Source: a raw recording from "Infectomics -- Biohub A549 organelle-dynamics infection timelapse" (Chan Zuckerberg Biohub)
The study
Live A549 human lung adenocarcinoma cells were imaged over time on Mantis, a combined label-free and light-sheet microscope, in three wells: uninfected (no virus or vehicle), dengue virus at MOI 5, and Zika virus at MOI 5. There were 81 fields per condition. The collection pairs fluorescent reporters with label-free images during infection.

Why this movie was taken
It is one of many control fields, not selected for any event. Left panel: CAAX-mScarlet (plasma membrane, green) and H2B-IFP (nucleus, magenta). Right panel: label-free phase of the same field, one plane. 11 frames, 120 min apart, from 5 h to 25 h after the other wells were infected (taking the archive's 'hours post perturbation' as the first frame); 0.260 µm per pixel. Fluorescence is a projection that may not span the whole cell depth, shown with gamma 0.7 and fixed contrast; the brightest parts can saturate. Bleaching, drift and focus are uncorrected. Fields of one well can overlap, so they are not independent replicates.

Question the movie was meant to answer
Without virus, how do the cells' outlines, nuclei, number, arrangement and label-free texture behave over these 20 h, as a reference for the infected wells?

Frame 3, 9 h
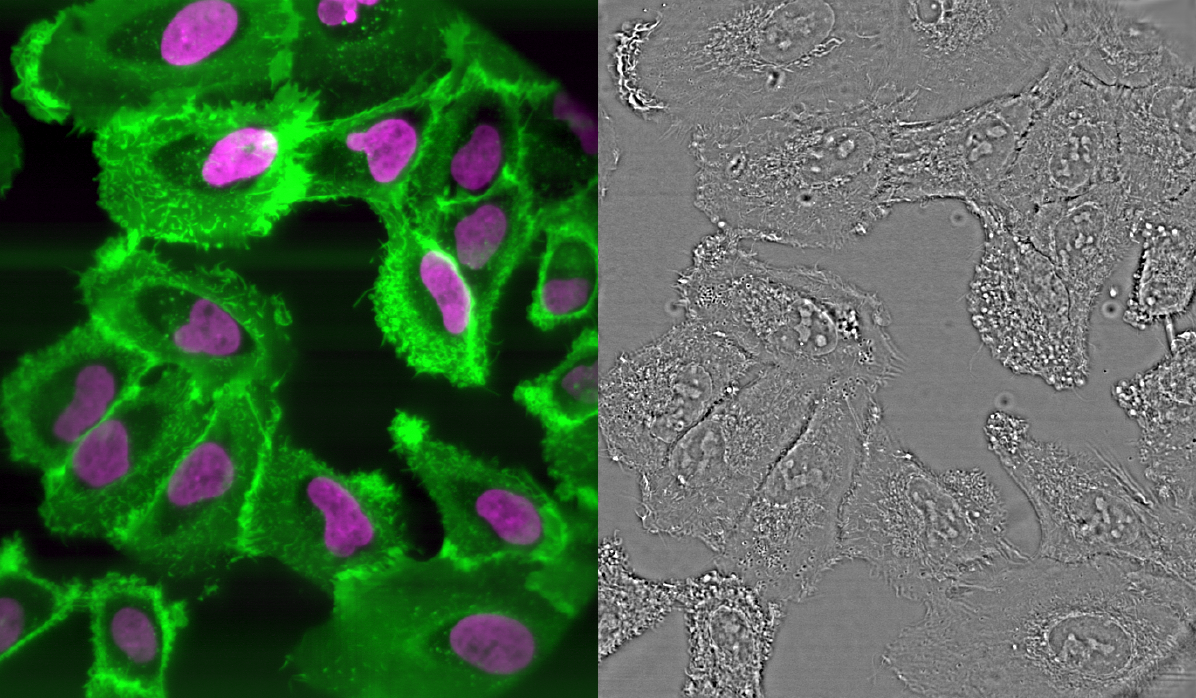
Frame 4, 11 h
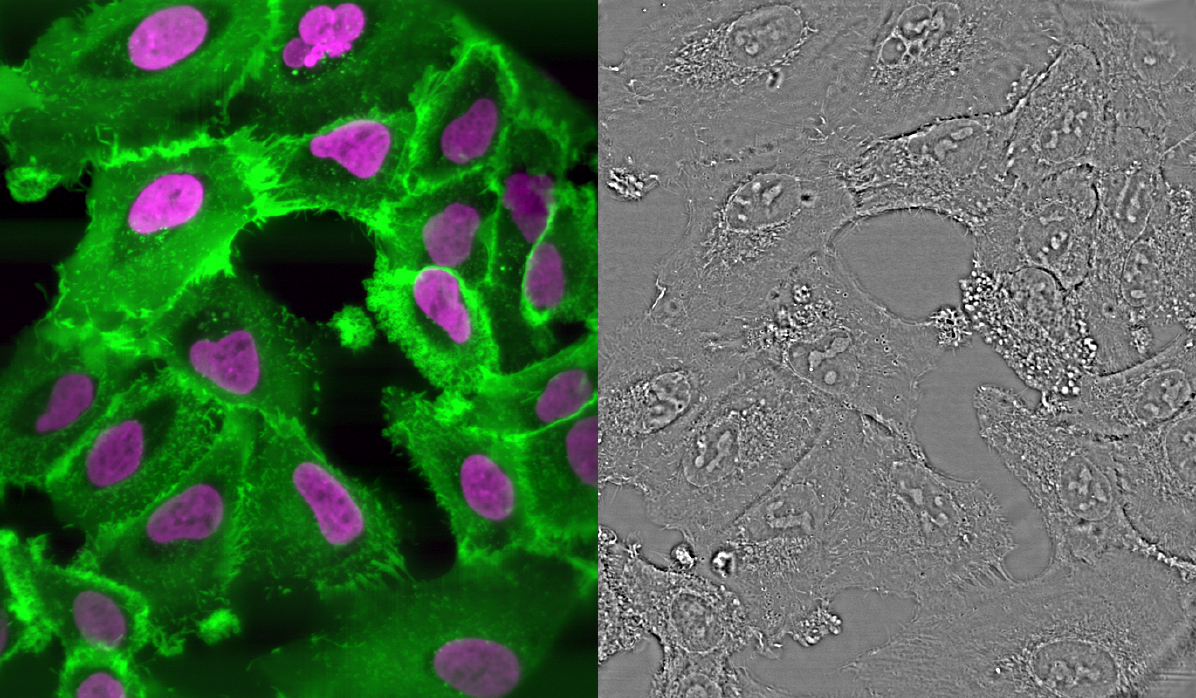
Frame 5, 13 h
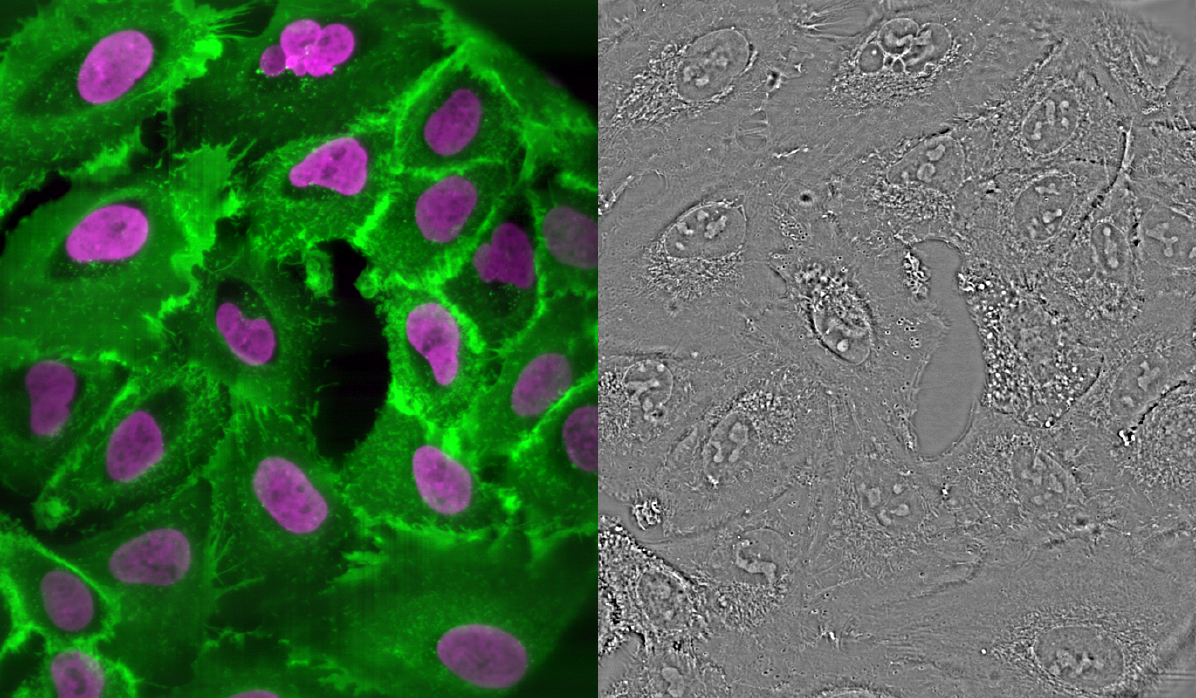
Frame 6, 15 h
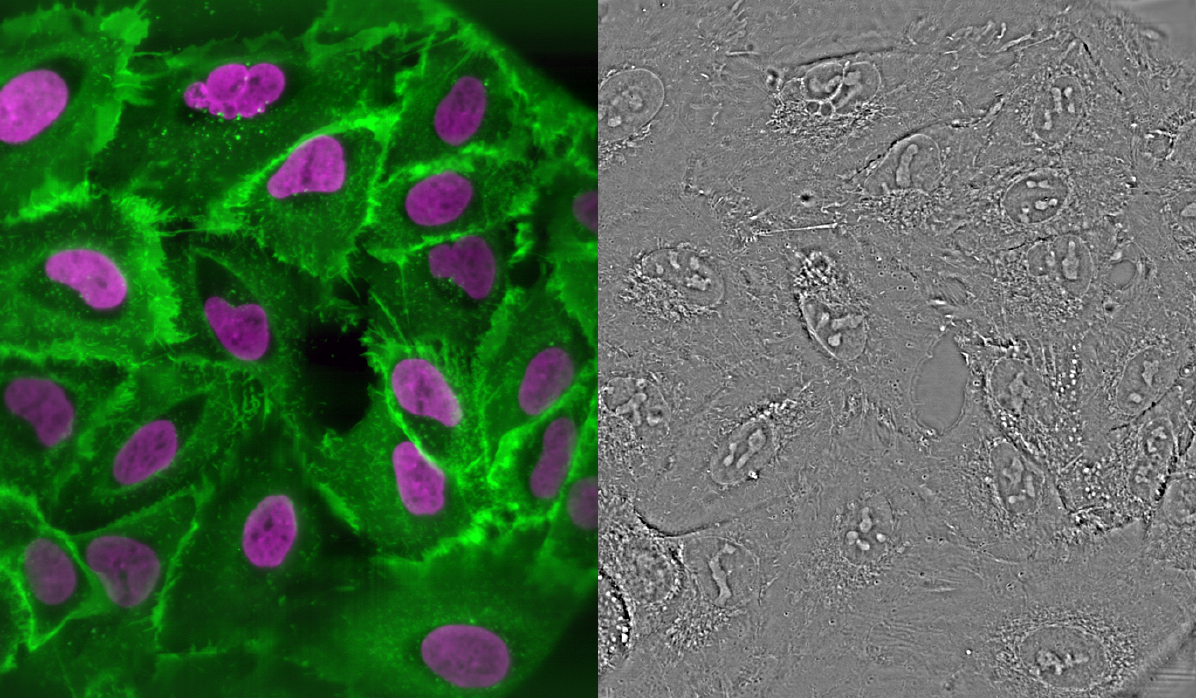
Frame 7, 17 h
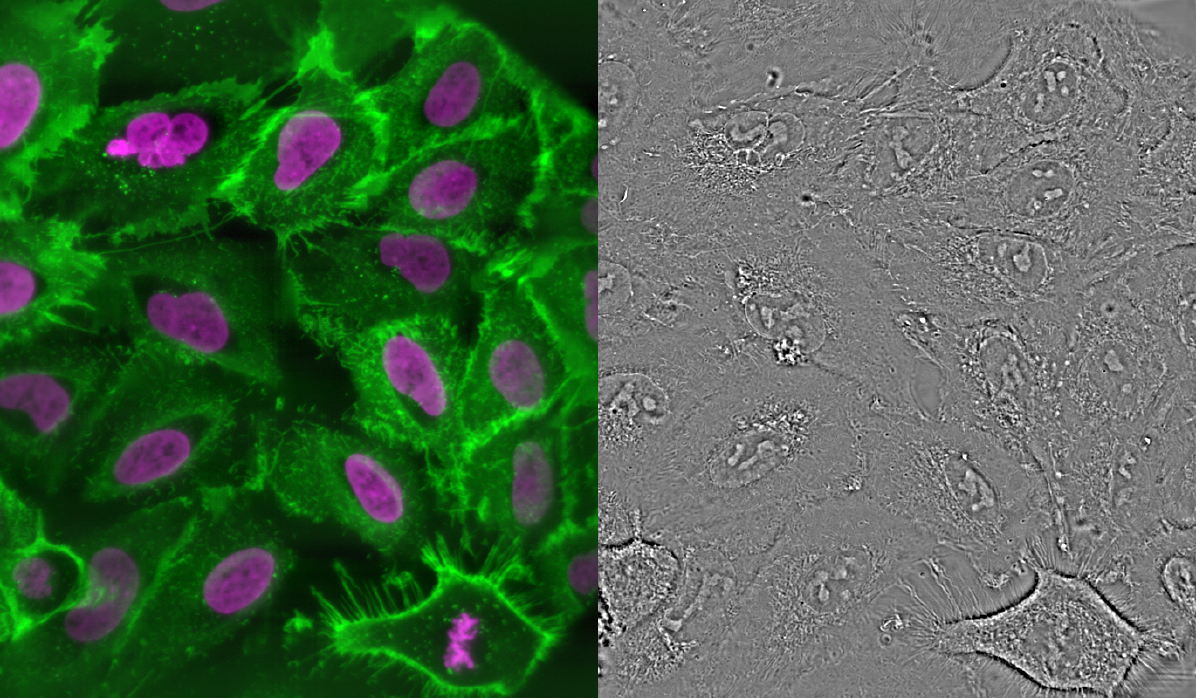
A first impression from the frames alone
A multilobed nucleus with buds stays intact through about 14 h of migration, while one bud becomes compact and bright. Seen: the nucleus is several joined lobes plus small H2B-positive buds, with CAAX puncta gathered beside them, clearest at 15-17 h. One bud looks denser and brighter at 17 h. The lobes then draw closer (19-21 h) without fragmenting or condensing for mitosis, and the cell keeps crawling. Known: lobes and micronuclei often follow chromosome missegregation, and micronuclear envelopes can rupture. Inference: the bud may be a micronucleus changing its chromatin or envelope state, and the nearby puncta may be endolysosomal membrane. Overlap of lobes in projection could also brighten the bud. It matters as a control because a similar nucleus in an infected well could be read as viral damage.

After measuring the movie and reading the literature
A side nucleus collapses in an uninfected cell
In one uninfected lung cancer cell with an oddly lobed nucleus, a pale round side nucleus lost its outline, stopped looking dark in the membrane channel and shrank to a dense bright clump within about four hours, which is best explained, though not proved, by a bursting micronucleus, while the main lobes stayed intact and the cell kept crawling.

No envelope marker or z-stack exists here, so rupture cannot be proved. What is seen is one bud of one cell in one movie.

An uninfected A549 cell, with two large nuclear lobes and several small buds, crosses the upper left of the field between 9 and 23 h. One bud (A) starts as a pale sphere of about 35-43 um2 with a smooth phase rim and a nucleolus-like dot. A smaller dense body (B) touches it from the start, so the bright clump at 17 h is not one bud that was simply followed throughout.

Between 13 and 17 h A's rim and dot disappear in phase. Its H2B turns clumpy at 15 h and compact at 17-19 h, rising from 0.56 to 1.5-1.7 of the adjoining lobe while its area falls to 22-26 um2. In the membrane channel it begins dark (0.3 of cytoplasm) and reaches 1.0 at 19 h. The main lobes keep their outlines and stay dark; small buds keep their rims.

The best explanation is that A's envelope lost its barrier and its chromatin collapsed, a micronuclear rupture (about 78%). Cause and origin are untested, and light damage is possible.

Several measurements count against certainty. Of 227 edge discs in ordinary nuclei, 15% have a CAAX ratio of 0.76 or more and 6% reach 0.98, so that channel alone cannot diagnose rupture. B was already less dark in CAAX although phase shows a rim near it. Normalised to the bleaching lobe, H2B in A rises, and B must supply most of the extra. Phase texture separates lobe from cytoplasm poorly. Projection could therefore produce part of the brightness, but not easily the rim loss and clumping in a bud that protrudes beyond the lobes.

At 21 h the bud looks less dense but still is not dark in CAAX. Decompaction or slipping under a lobe both fit.

The puncta are no denser than at other nuclei, and the lobes drawing closer was judged by eye only.

Five other movies (control, dengue, Zika) show budded or lobed nuclei but no second collapse. A screen flagged 2 of 118 bud-like detections, both this bud; its threshold was post hoc and its recall low, so no rate follows.

The record has no paper. The biology is established: ruptured micronuclei compact (PMC12129451) and rupture is generally irreversible. What remains is a modest control lesson: this uninfected well contains one collapsing side nucleus, so the same sight in an infected well need not be viral damage.

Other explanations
1. Overlap or merger with B or a lobe as the sole cause of brightening: about 10%. For: B touches A, the lobe-normalised total rises, and projection adds overlapping signal. Against: the bright part protrudes beyond the lobes and covers 21-26 um2 at 1.5-1.7 times the lobe, while B is 6-7 um2; overlap with B would not remove A's phase rim and dot. B contributing part of the brightness is likely.

2. A intact but rotated, flattened or out of the single phase plane, under CAAX-bright membrane: about 9%. For: one phase plane, and the CAAX null shows overlying signal can mimic lost exclusion. Against: neighbouring lobes and buds stay sharp, and H2B becomes clumpy then compact.

3. Apoptosis, mitosis, or nuclei of two cells: about 3%. Against: one cytoplasm, lobes interphase-like for about 14 h, continued movement.

4. Endolysosomal attack suggested by puncta: not supported; density is ordinary. Their identity is untested.

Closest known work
- Nearest: PMC12129451 (opened at passages). RPE1 and U2OS with H2B-emiRFP703 and NLS-Dendra2; states that ruptured micronuclei compact after rupture, citing Hatch 2013 and Vietri 2020. Same: H2B compaction. Differs: rupture called by NLS loss, mostly drug-induced, not A549, no phase or CAAX in the passages read.
- PMC6465242 (passages): collapsed micronuclei in unperturbed cancer cells, invaded by ER membrane; CHMP7, LAP2 and ER markers.
- PMC11445188 (passages): laser-induced rupture; says rupture is generally irreversible.
- PMC8080619 (passages): review; the abstract says rupture is frequent and irreversible.
- PMC9894866 (passages): live NLS, cGAS and H2B imaging.
- PMC8605325 (opened): search words matched only references; abstract on rupture timing.
- PMC3749778, an id tried from memory for Hatch 2013: not in the open collection. Hatch and Vietri known only through citations.

Left as new: one spontaneous case in A549 seen with phase, CAAX and H2B together.

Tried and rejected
- Overlap as sole cause: disfavoured by position, area and rim loss, but B's contribution stands.
- Bleaching or gain: median nuclear signal falls 0.297 to 0.240 from frame 3 to 9 while the bud brightens.
- Saturation: frame 7 partly saturated; frame 8 is not and gives a similar lobe ratio.
- CAAX as a stand-alone rupture test: rejected by the null.
- Puncta enrichment: not found.
- Sibling-bud points in a check were badly centred; redone in checks. The frame 4 point falls on or beside B and is not a control.
- Frame 3 lobe reference in a check fell on background and was discarded.
- Projection, display scaling and sampling: projection could create part of the brightness and hide lost or moved material; 8-bit display saturates B and frame 7; 2 h sampling could join different buds.

